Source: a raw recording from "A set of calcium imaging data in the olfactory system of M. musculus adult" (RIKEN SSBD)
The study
The authors use in vivo two-photon GCaMP imaging in adult mice to record sensory neurons, their axon terminals in olfactory bulb glomeruli, and mitral/tufted cells, comparing activity during nasal airflow and during odors.

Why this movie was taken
It is one of repeated trials on the same field at several airflow rates (files at 50, 100, 200 and 300, probably mL/min), collected to compare airflow strengths. It shows mitral/tufted cell dendrites in glomeruli; GCaMP variant not recorded. Both panels show the same 509 x 509 µm field (1.99 µm per pixel). Left: fluorescence in gray, lightly smoothed. Right: dF/F against the mean of 0-9 s, blurred by 4 µm: black no change, red to yellow to white increases (+30, +80, +150% or more), blue to cyan decreases (-25, -50%). 104 frames, 0.429 s apart, 3-frame running mean, 0.0-44.2 s of a 45 s recording. Stimulus times were not recorded; onset near 13 s is only inferred from sampled trials of the series, and the end is unknown. No motion or bleaching correction; sniffs are not resolved, and fast flicker or banding may be aliasing.

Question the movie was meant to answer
Does calcium signal in mitral/tufted dendrites change during nasal airflow at this rate, and if so where, when and in which direction?

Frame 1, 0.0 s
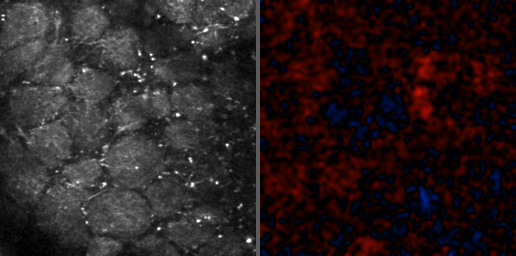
The apical dendrites of mitral and tufted cells, the olfactory bulb's output neurons, fill the rounded glomeruli packed across this field, most roughly 70-130 µm wide. From other work, each glomerulus gathers axons of sensory neurons expressing one odorant receptor. Their glutamate depolarizes the tufts, calcium enters through NMDA receptors and voltage-gated channels, and GCaMP brightens; periglomerular and short-axon cells can hold this back. Olfactory sensory neurons also differ in mechanical sensitivity, and airflow alone has been reported to drive their axons in about half of glomeruli [PMC13116878], so airflow without added odor could excite some channels and, through inhibition or lost input, quiet others. This trial tests that at one flow rate.

The network is now probably at rest, about 13 s before the inferred onset. GCaMP fills the glomerular neuropil at moderate, fairly even levels, outlining tufts against darker gaps that probably hold juxtaglomerular cell bodies and vessels. The bright specks and thin processes between glomeruli could be dendrite or axon segments, but their identity is not established here. Much of the field starts 2-3% above its 0-9 s mean, with a patch of upper-right neuropil about 12% above it and a small one in the lower right below it. Other trials of this field also start high, so the broad excess probably reflects the start of scanning rather than shared activity; the local patches could be spontaneous or breathing-linked.

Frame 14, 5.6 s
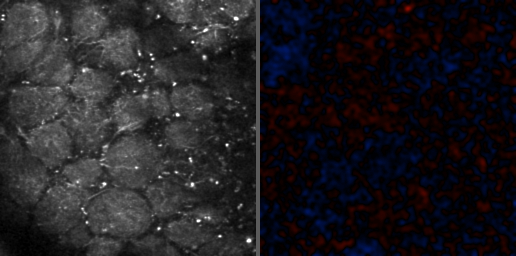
The mitral and tufted tufts stay at rest, with no sustained rise or fall in calcium in any glomerulus. The patch of raised signal in the upper right and the lowered one in the lower right are both gone by 0.9 s, which fits brief fluctuations. The weak field-wide elevation at the start drains over about the first 1.3 s. The same early fall occurs in other trials of this field, so bleaching or settling at the start of scanning explains it better than shared activity ending.

Weak differences then drift between groups of glomeruli. One patch of glomerular neuropil in the upper left rises by about 7% near 3.9 s, is back at baseline by 4.7 s and lies about 5% below it by 5.6 s. If neural, this is probably spontaneous or breathing-linked input reaching the tufts of one glomerulus. These fluctuations set the background that any airflow response must exceed.

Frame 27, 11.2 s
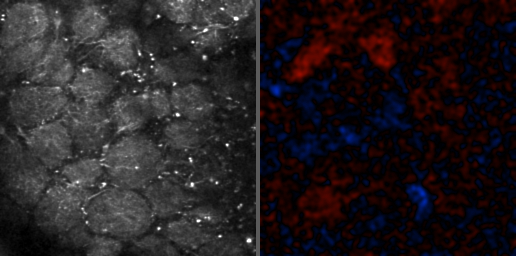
The tufts of individual glomeruli are beginning to diverge, with modest calcium rises in some while others stay level or dip. One whole glomerulus at the left brightens by about 5% near 6.4 s, like earlier fluctuations. From about 8.6 s the changes last longer. A lower-left glomerulus stays about 6% raised through 11.2 s, a mid-right one rises and largely fades, and a broad upper-left rise narrows to one elongated patch of neuropil that strengthens to about 9%. A neighboring upper glomerulus is raised by about 10% at 11.2 s. Such glomerulus-sized patches fit separate sensory input channels better than uniform drift does.

The tufts of one glomerulus in the lower right, beside the large lower-center one, stay about 5% below baseline from 8.6 s, deepest in a small crescent, and weaker dips appear centrally. Reduced input or local inhibition could lower calcium there; sideways tissue displacement is far too small to do it, though a slight focus change is not excluded.

These changes precede the inferred 13 s onset, so they are probably ongoing spontaneous or breathing-linked activity, although an earlier airflow onset cannot be excluded.

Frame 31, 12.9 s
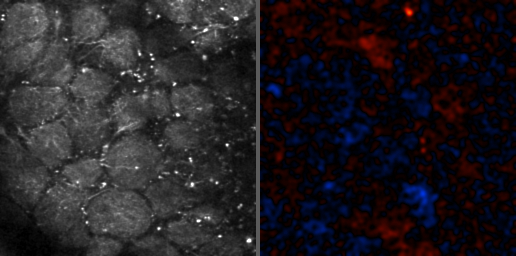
The tufts that were raised at 11.2 s mostly return toward rest, so those rises were passing episodes. Calcium in the elongated upper-left neuropil fades over about 1.2 s and is near or slightly below baseline by 12.4 s, and the lower-left glomerulus loses its weak rise over the same period. Input to these tufts probably ended, leaving calcium to be cleared and GCaMP to unbind it. Their decline makes sustained drive by an early airflow less likely, though a brief response is not excluded.

The upper glomerulus also dims by 12.4 s but partly recovers at 12.9 s, as rises of 4-5% appear near the bottom of the field and in a mid-right glomerulus. These are no larger than earlier fluctuations. A tiny spot near the top brightens from 12.4 s, as one close by did briefly near 5.6 s, perhaps a single process; it fills no glomerulus and says nothing about a response.

The lower-right decrease persists and broadens within its glomerulus, to about 8% below baseline, which fits reduced input or local inhibition. No field-wide airflow response is evident yet.

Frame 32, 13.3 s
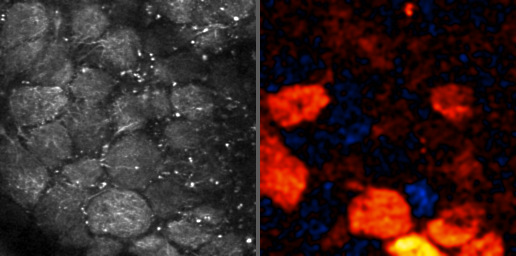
A subset of mitral/tufted tufts has abruptly switched on, probably at airflow onset, since the timing matches the inferred 13 s and the same glomeruli start at the same moment in repeat trials at this rate, which spontaneous activity would not do. Within one frame step, calcium rises by roughly 20-40% in about six glomeruli: two along the left, one mid-right, and three in the lower center and right. A seventh, at the bottom edge, reaches about 80%. The three-frame averaging probably blunts the rise and blurs its start, so the weak bottom and mid-right signals at 12.9 s may have been its foot.

Each rise fills a glomerulus and stops at its border, and the same tufts brighten in the raw fluorescence, which argues against tissue movement. Sensory axons of certain receptor types probably release glutamate together, exciting all the tufts sharing that glomerulus. Mechanical sensitivity or trace odor could drive them.

Many neighbors stay near baseline, so the response is selective. The lower-right decrease neither deepens nor spreads, and it began earlier, so it is not evidence of airflow-evoked inhibition.

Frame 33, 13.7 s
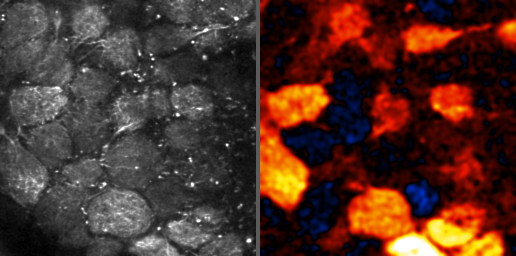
The airflow-timed response is growing and recruiting more glomeruli. Tufts already active gain calcium in one frame step: the bottom-edge glomerulus reaches the 150% ceiling over most of its area, the lower-right one about 90%, and the lower-left one about 60%, so their excitatory input is probably continuing. At least four more glomeruli join: two along the top, one at the upper-right edge and a weaker one near the center. Smaller rises of 10-15% appear in the upper-left strip of neuropil and the glomerulus beside the elongated upper one. Line-by-line scanning might explain the lag at the top, but the central glomerulus lies at the same scan level as two that were already active, so weaker or slower sensory input probably delayed it. A thin process leaving the elongated upper glomerulus brightens with it, probably a dendrite of a cell with its tuft there.

Just right of and below the upper active left glomerulus, and in one farther down, decreases look more continuous and glomerulus-shaped, but at 2-4% they are no larger than earlier fluctuations. Inhibition by periglomerular or short-axon cells, or reduced sensory input, could be starting there. The older lower-right decrease barely changes.

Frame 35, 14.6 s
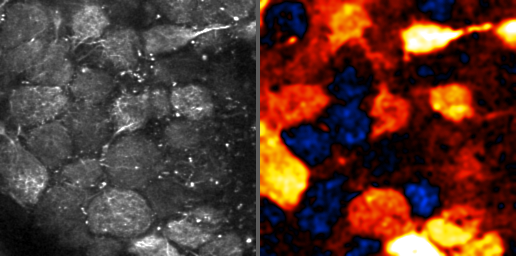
The active glomeruli now follow different time courses. The mitral/tufted tufts in the upper of the left pair and the large lower-center glomerulus peak near 60% at 14.2 s, then fall to under two thirds of that by 14.6 s. Adapting sensory input or feedback inhibition within the glomerulus could end such early responses. Later-recruited tufts keep gaining: the top glomerulus left of the elongated one reaches about 55%, while the elongated glomerulus, its attached process and the upper-right-edge glomerulus climb steadily, the two glomeruli to about 135%. The bottom-edge and lower-left glomeruli stay strongly raised. The top glomerulus nearly copies the left one a frame later, which scan order could explain, but the steady climb of the elongated and edge glomeruli needs input of a different course.

Calcium falls to 5-8% below baseline in several tufts near the active left pair and about 12% below in the lower-right glomerulus, while one in the upper-left corner barely begins to dip. Their glomerular outlines fit active suppression or withdrawn input better than movement. The dips deepen even as one active neighbor fades, so that neighbor alone probably does not drive them. In odor experiments, such suppression nearly always came with less glutamate reaching the tufts, favoring lost input over lateral inhibition [PMC8059884].

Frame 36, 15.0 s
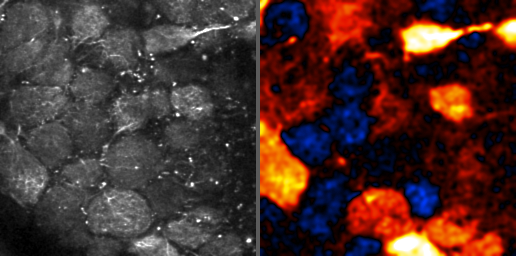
Most active tufts are now losing calcium together, so the early phase of the airflow-timed response is subsiding. In one frame step, the upper of the left pair and the weaker central glomerulus lose about half or more of their remaining rise. The top glomerulus left of the elongated one and the lower-right one also fall clearly, and the lower-left one falls less. Such quick loss suggests that excitatory input has dropped and calcium is being cleared, through sensory adaptation, feedback inhibition or a passing breathing phase.

The elongated upper glomerulus with its process and the upper-right-edge one barely change, while the bottom-edge glomerulus dims only slightly. Sustained input to these channels is likely, since slow indicator decay alone would not explain why neighbors fade faster. Thin strands outlast the general signal in the central glomerulus, perhaps dendrite branches with slower clearance.

The decreases near the left pair persist and deepen slightly, to 6-10%. They do not track the fading neighbors, so longer-lasting inhibition or withdrawn sensory input remains plausible.

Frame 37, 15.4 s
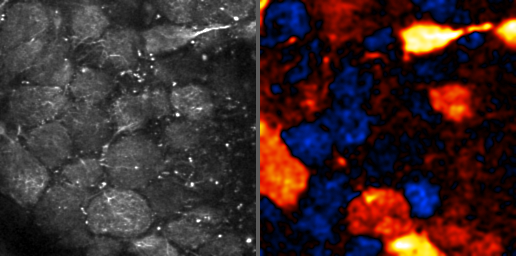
The early excitation keeps draining from most active mitral/tufted tufts, while the longest-lasting channels hold on. Calcium in the top glomerulus left of the elongated one, the upper of the left pair and the weak central one is now close to baseline, apart from a few residual patches. The lower-left and mid-right glomeruli lose roughly a quarter to a third of their remaining rise and the lower-right one more than half. The large lower-center one, which fell earlier, barely changes, so decline is not uniform. The bottom-edge glomerulus now also starts to fade clearly, from about 140% to 100%, whereas the elongated upper glomerulus and the upper-right-edge one stay above 110%, probably still receiving input.

The established decreases persist, and weak new dips appear in the glomerulus beside the elongated one and in upper-left neuropil. Inhibition may be spreading there or sensory input dropping; the fading of a weak diffuse rise may have revealed these dips, but it cannot by itself push tufts below their resting level.

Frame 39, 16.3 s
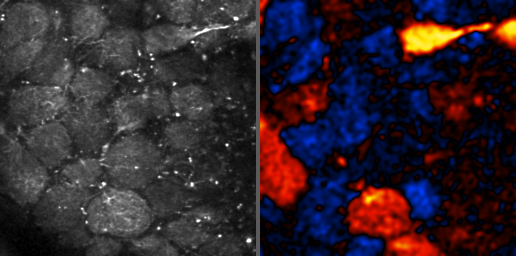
The response is now narrowing to a few channels, and even the longest-lasting tufts have begun to lose calcium. The elongated upper glomerulus falls from about 120% to 85%, and its process and the upper-right-edge glomerulus dim with it. Their late recruitment is thus followed by a late decline, as expected if their sensory input is delayed or prolonged. The bottom-edge glomerulus drops fastest, from about 100% to 35%. The mid-right one loses most of its remaining rise, and the lower-right one is nearly at baseline. The lower-left glomerulus fades from about 40% to 25%, while the lower-center one holds near 28%, so drive to its tufts probably persists.

Decreases of 7-15% widen across upper-left neuropil, around and below the active left glomerulus and beside the elongated one. The upper-left strip and the glomerulus beside the elongated one rose briefly with the onset, so their tufts have swung from weak excitation to suppression. A large central glomerulus stays within about 2% of baseline, which argues against drift or bleaching of the whole field. Inhibition outlasting excitation, or a drop in resting sensory input, is more likely.

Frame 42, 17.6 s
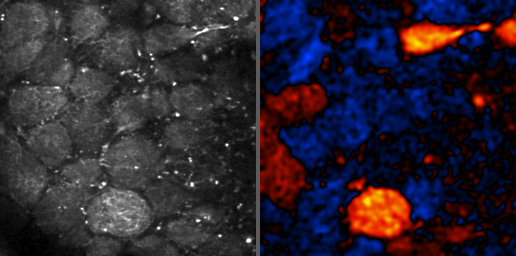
The mitral/tufted tufts of the large lower-center glomerulus are being excited again while most other channels keep losing calcium. Their rise grows from about 28% to 46%, and the whole glomerulus brightens in raw fluorescence. A second increase needs new calcium entry, so this is not just slow decay; renewed sensory input or relief from inhibition could cause it. The same second rise comes within about half a second of this time in two repeat trials, so it is tied to the stimulus rather than spontaneous. The upper of the left pair, another early responder, stops falling and holds near 12%, spread more evenly, which suggests weak continuing drive.

Calcium in the elongated glomerulus, its process and the upper-right-edge one declines more slowly than in the bottom-edge glomerulus, now only about 10% raised. The lower-left fades further, and the mid-right falls about 5% below baseline, leaving one small bright spot at its outer side.

Dips in the upper left deepen to about 14% in the elongated strip. The dip immediately beside the lower-center glomerulus weakens as that glomerulus reactivates, which argues against simple inhibition from this neighbor.

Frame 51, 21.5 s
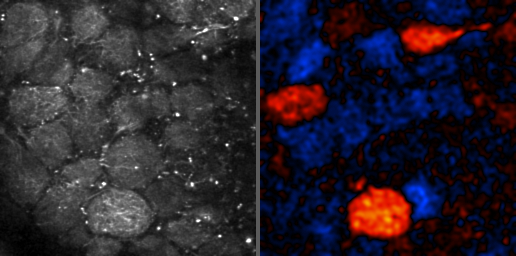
The response is settling into sustained but fluctuating drive in two early-responding glomeruli, while the late channels run down. Calcium in the lower-center tufts sags from about 46% to 28% by 19 s, recovers to 47% by 20.6 s and eases to 40% by 21.5 s. The upper of the left pair moves roughly oppositely, reaching 19% near 19 s, falling to 13% around 20.4 s and returning to 20% at 21.5 s. These refills imply renewed calcium entry in separate channels, and their opposite timing argues against a shared brightness change. Repeat trials show the same opposed swings about 3 s apart, so they follow the stimulus. Slow network interplay could make them, or rhythmic drive at different phases in the two channels, aliased by slow scanning.

The elongated glomerulus and its process decline to about 30%, and the upper-right-edge and lower-left glomeruli approach baseline, as expected if their input has largely ended.

The dip beside the lower-center glomerulus deepens again from about 10% to 15%. In one trial at a higher flow the same dip forms although the lower-center tufts are no longer raised, so inhibition from that neighbor is not required, and withdrawn sensory input or suppression from elsewhere is more likely.

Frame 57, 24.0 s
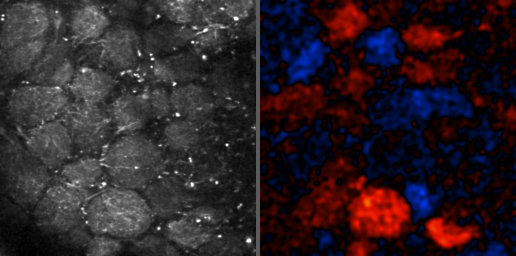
Activity is being redistributed: the two sustained glomeruli lose drive while other mitral/tufted tufts begin to fill. Calcium in the upper of the left pair holds near 22% until 22.3 s, then falls to 8%. The lower-center tufts dip and recover to 39% at 22.7 s, then drop to about 26% at 24.0 s. The elongated glomerulus and its process keep running down.

The top glomerulus left of the elongated one rises gradually from about 22 s. From about 23.6 s the lower-right glomerulus climbs quickly to about 25%, the left one of two neighbors at the bottom edge swings from 5% below baseline to 15% above, and weaker rises appear in lower-left neuropil and just below the elongated glomerulus. In repeat trials and at other flow rates most of these glomeruli begin to rise within a frame or two of the same moment, and in one higher-flow trial channels still strongly driven collapse here. The airflow therefore probably stops near 23 s, about 10 s after it began, and this is the start of an offset response.

The broad dip below the left glomerulus lifts to near baseline. Dips in the upper left, beside the elongated glomerulus and beside the lower-center one still persist at about 11%, so release from suppression is local so far.

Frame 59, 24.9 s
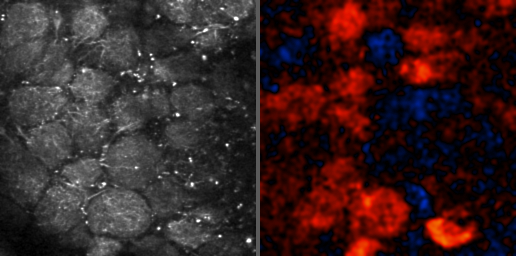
A second, weaker wave of excitation is spreading across many mitral/tufted tufts while the lower-center glomerulus continues to lose drive. Calcium climbs through both frame steps in the glomerulus just below the elongated one, to about 27%, and in the lower-right glomerulus, to about 33% and more in its lower crescent. The left bottom-edge glomerulus, which was slightly suppressed during the early response next to the strongly driven one, rises to about 33%. The top glomerulus, one between it and the broad central dip, and left and lower-left tufts rise more modestly. Meanwhile the lower-center tufts sag to roughly 20%, so a uniform brightness change cannot explain the pattern. Since the same wave follows at this time in repeat trials, it is probably a response to the airflow ending, through renewed resting input or rebound from inhibition.

The upper-left dip shrinks to near baseline, and the one beside the lower-center glomerulus to about 3%, while the one beside the elongated glomerulus remains near 6%. Suppression is easing, although diffuse signal from the widespread rise could mask part of it. The surviving dip cores suggest some tufts remain inhibited or without input.

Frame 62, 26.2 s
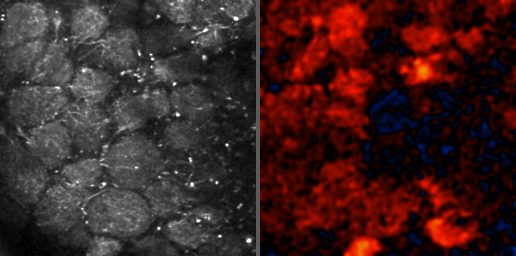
Suppression is lifting from most of the quieted mitral/tufted tufts as the second wave of weak excitation spreads. The glomerulus beside the lower-center one recovers steadily and becomes about 12% raised by 26.2 s, while the lower-center tufts themselves sag to roughly 13%. Recovery as this active neighbor fades could be inhibition from it easing, but returning sensory input would look the same, and many suppressed tufts without such a neighbor recover over the same seconds.

The dip beside the elongated glomerulus fills to about baseline, and the upper-left one is gone. The elongated strip that had been the deepest part of that dip, about 15% below baseline, now stands nearly 20% above it; it is probably the patch that fluctuated before airflow. The strip thus overshoots rather than just recovering, as in rebound after inhibition or renewed strong input. The left bottom-edge glomerulus gains slightly, to about 40%, whereas the lower-right crescent eases, so drive is still shifting between channels.

Of the broad central dip, the right part returns to baseline, but one glomerulus-shaped core stays about 3% low. A uniform upward drift alone would not spare it, so its tufts are probably still inhibited or without input.

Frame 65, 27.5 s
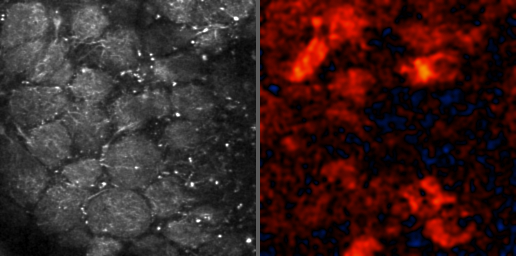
The second wave is contracting from a broad, weak rise into a few separate channels. Calcium falls toward baseline across much of the left and lower-left neuropil and in the lower-center tufts, so weak drive to many mitral/tufted cells has probably ended, although part of this diffuse signal could come from out-of-focus neuropil. The elongated upper glomerulus and its process also keep running down.

Against this decline, the upper-left strip climbs to nearly 30%, with a sharper border, and brightens in raw fluorescence. The glomerulus just above the lower-right one, beside the lower-center one, also gains, to nearly 20%. Both had been among the most suppressed tufts during the airflow response, so these channels have reversed sign: they were held down then and are excited now. Lateral inhibition lifting, with rebound firing, or sensory input returning strongly could do this. The glomerulus below the elongated one holds near 40%, while the lower-right crescent and left bottom-edge glomerulus ease. Such opposite courses need channel-specific input.

The central dip's core loses its glomerular outline and nears baseline as surrounding signal falls. Diffuse brightening therefore cannot be masking it; local inhibition is probably easing or sensory input returning. Faint dips just to its right are no larger than flicker.

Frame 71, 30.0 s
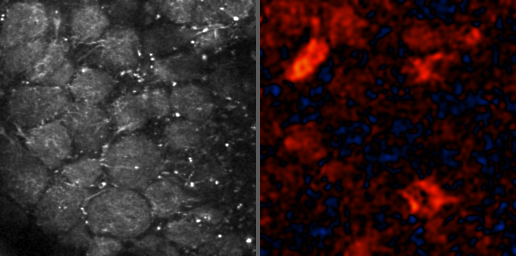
The second wave is ending in most mitral/tufted tufts, leaving two glomerulus-sized patches with sustained calcium. The upper-left strip holds near 27% throughout, and the glomerulus just above the lower-right one stays near 20% around a low core. Holding this level while neighbors decay probably requires continuing calcium entry, from persistent sensory input or less inhibition. The low core could reflect uneven dendritic activity; label fills this glomerulus fairly evenly in raw fluorescence, so missing label is unlikely.

The top glomerulus left of the elongated one drains gradually to about 14%. The lower-right crescent and the left bottom-edge glomerulus fall to roughly a third to half, while the glomerulus below the elongated one slips from nearly 40% to 20%. Their drive has probably weakened or ended. One left glomerulus, suppressed during the airflow response, begins to brighten at 30.0 s, to about 10%.

A small dip beside the strip emerges late in the interval, only 2-3% deep and no larger than flicker. Central tufts are back at baseline, so strong suppression has not returned there.

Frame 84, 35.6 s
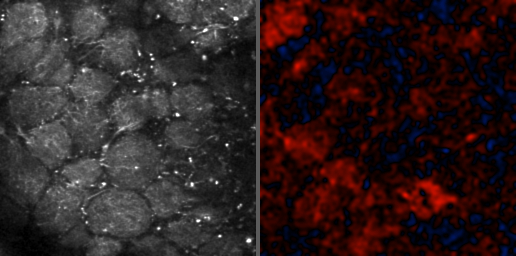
The second wave's last strong channels are changing one after another. The upper-left strip eases from about 26% to 18% by 33.9 s, then fades to one small spot and about 5% by 35.6 s, so drive to its mitral/tufted tufts has probably ended. The glomerulus just above the lower-right one strengthens to about 24% near 32.6 s, its low core filling, then weakens to about 14% as the core reopens. A core that fills favors uneven dendritic activity. The glomerulus below the elongated one drops to near baseline by about 31.8 s and the elongated one to about 5%.

The left glomerulus, suppressed during the airflow response, strengthens to about 14% by 30.9 s and stays 8-14% raised through 35.6 s, so it too is now excited. Beside the strip, the dip reaches about 7% by 30.9 s, stays there while the strip weakens and eases only slightly after it has faded. That poor match gives no clear support for inhibition from the strip; withdrawn input could do the same.

By 35.6 s the upper-left corner glomerulus, another formerly suppressed one, reaches about 14%, and weak rises reappear in the lower left. Slow recovery after airflow or spontaneous, breathing-linked input could drive them.

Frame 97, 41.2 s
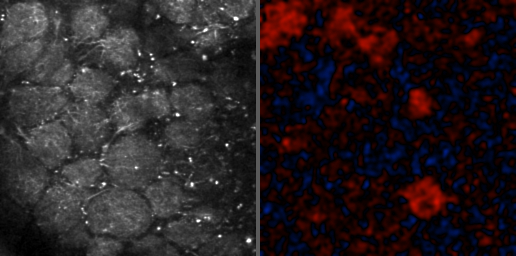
Activity is moving between a few separate channels rather than simply running down. The mitral/tufted tufts of the glomerulus just above the lower-right one regain calcium, reaching about 25% at 39.9-40.3 s as the low core fills, then fall to roughly 15% by 41.2 s as the core partly reopens. A core that fills and empties again supports uneven dendritic activity over missing label. This glomerulus stays raised at this stage in other trials of the field too, so it is probably a lasting after-effect of the airflow rather than chance activity.

The left glomerulus loses its weak rise by about 40 s, and the lower-left one, up to 13% near 37 s, falls to about 4%. The glomerulus beside the elongated one and a compact one right of center then rise by 40.3 s to about 15% and persist, while the upper-left corner glomerulus stays 14-19% raised throughout. Such divergent courses need channel-specific input, possibly spontaneous or breathing-linked.

Faint dips beside the compact glomerulus, at most about 5% deep, precede its rise, so inhibition from it is not their obvious cause. They are close to the size of ordinary fluctuations.

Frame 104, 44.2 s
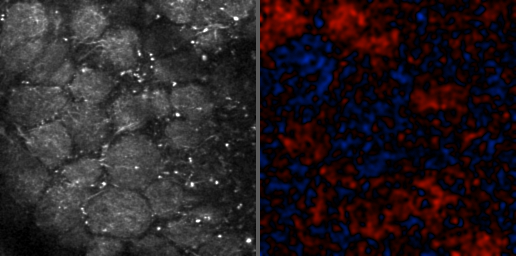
Weak activity is still moving between mitral/tufted channels as the recording ends. The glomerulus just above the lower-right one keeps a ring of raised calcium, averaging 10-13%, until about 43.3 s, then drops to about 6% by 44.2 s, so its drive has probably waned. The compact glomerulus right of center fades by 42.9 s. A rise of 5-9% then spans it and its right-hand neighbor, so a second set of tufts has probably gained input. Weak rises also cross the lower-center neuropil from 42.9 s and reach the lower-right edge by 43.8 s. The upper-left corner, top and neighboring upper glomeruli remain about 10-15% raised.

Shallow decreases of about 5% broaden in the upper left from 42.1 s, and similar central dips peak near 43.3 s, then fragment. They are no larger than the fluctuations before airflow.

These late changes look mostly spontaneous or breathing-linked. The clearest airflow-timed effects remain the abrupt, selective excitation from 13.3 s, the suppression that followed it in many tufts, and their release with a second wave from about 23.6 s. The last two recur at the same times in other trials, so airflow probably ended near 23 s; whether lost input or inhibition caused the suppression is unresolved.

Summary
Sensory axons excite mitral/tufted tufts within each glomerulus, and local interneurons can restrain them. GCaMP reports the resulting calcium. From 0 to 13 s, tufts showed only weak fluctuations, about 10% or less. At 13.3 s, calcium rose abruptly in about seven glomeruli, and by 13.7 s at least four more had joined. Peaks ran from about 30% to the 150% display ceiling. Most early responders drained by 16.3 s, while the elongated upper glomerulus decayed more slowly. The lower-center tufts and the upper of the left pair stayed active until 22-24 s, swinging in opposition about every 3 s. From 14.6 s many other tufts fell below rest, by 7-16% at 16-23 s.

From about 23.6 s a second wave engaged a partly different set, including several suppressed glomeruli, while the sustained ones faded. Two of these, the upper-left strip and the glomerulus beside the lower-center one, stayed raised longest. Weak activity then moved between channels until 44.2 s.

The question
Yes: calcium changes in both directions. Increases begin at 13.3-13.7 s along the left, in the lower center and right, mid-right and along the top. Decreases follow around the left pair, in the upper left, beside the elongated and beside the lower-center glomeruli. The glomerular outlines, the negligible sideways movement and a central glomerulus that stays within about 3% of baseline argue against movement or drift. The same pattern recurs in two repeat trials at this rate, so it is tied to the stimulus. The simultaneous change near 23-24 s, also seen at other rates, suggests airflow lasted about 10 s.

Without a stimulus trace, onset and offset remain inferred. The movie cannot separate mechanical drive from trace odor, or inhibition from lost input. One trial at a higher rate kept some channels active longer and silenced the lower-center and upper-left-pair tufts after their first peak, so rate probably matters, but more trials are needed.

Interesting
1. Suppressed tufts overshoot at the end. The upper-left strip goes from about -15% to nearly +30%, and the glomerulus beside the lower-center one from about -15% to +20%, then stays raised for over 10 s. The reversal is secure and repeated; its cause, rebound from inhibition or returning sensory input, is not. Varying airflow duration, while imaging glutamate in the same tufts, would test it.

2. The suppression does not need its obvious neighbors: in the higher-flow trial the same glomeruli dip although the lower-center and upper-left-pair tufts are not raised. In odor experiments, suppressed calcium nearly always came with less glutamate [PMC8059884]. Loss of resting sensory input is therefore a good guess, with lateral inhibition still possible. Blocking GABA receptors would separate them.

3. Two sustained glomeruli swing in opposition about 3 s apart, at similar times in repeats at this rate. This could be slow interplay, or faster rhythmic drive at different phases, aliased by the scan. Faster imaging with an airflow and breathing record would decide.

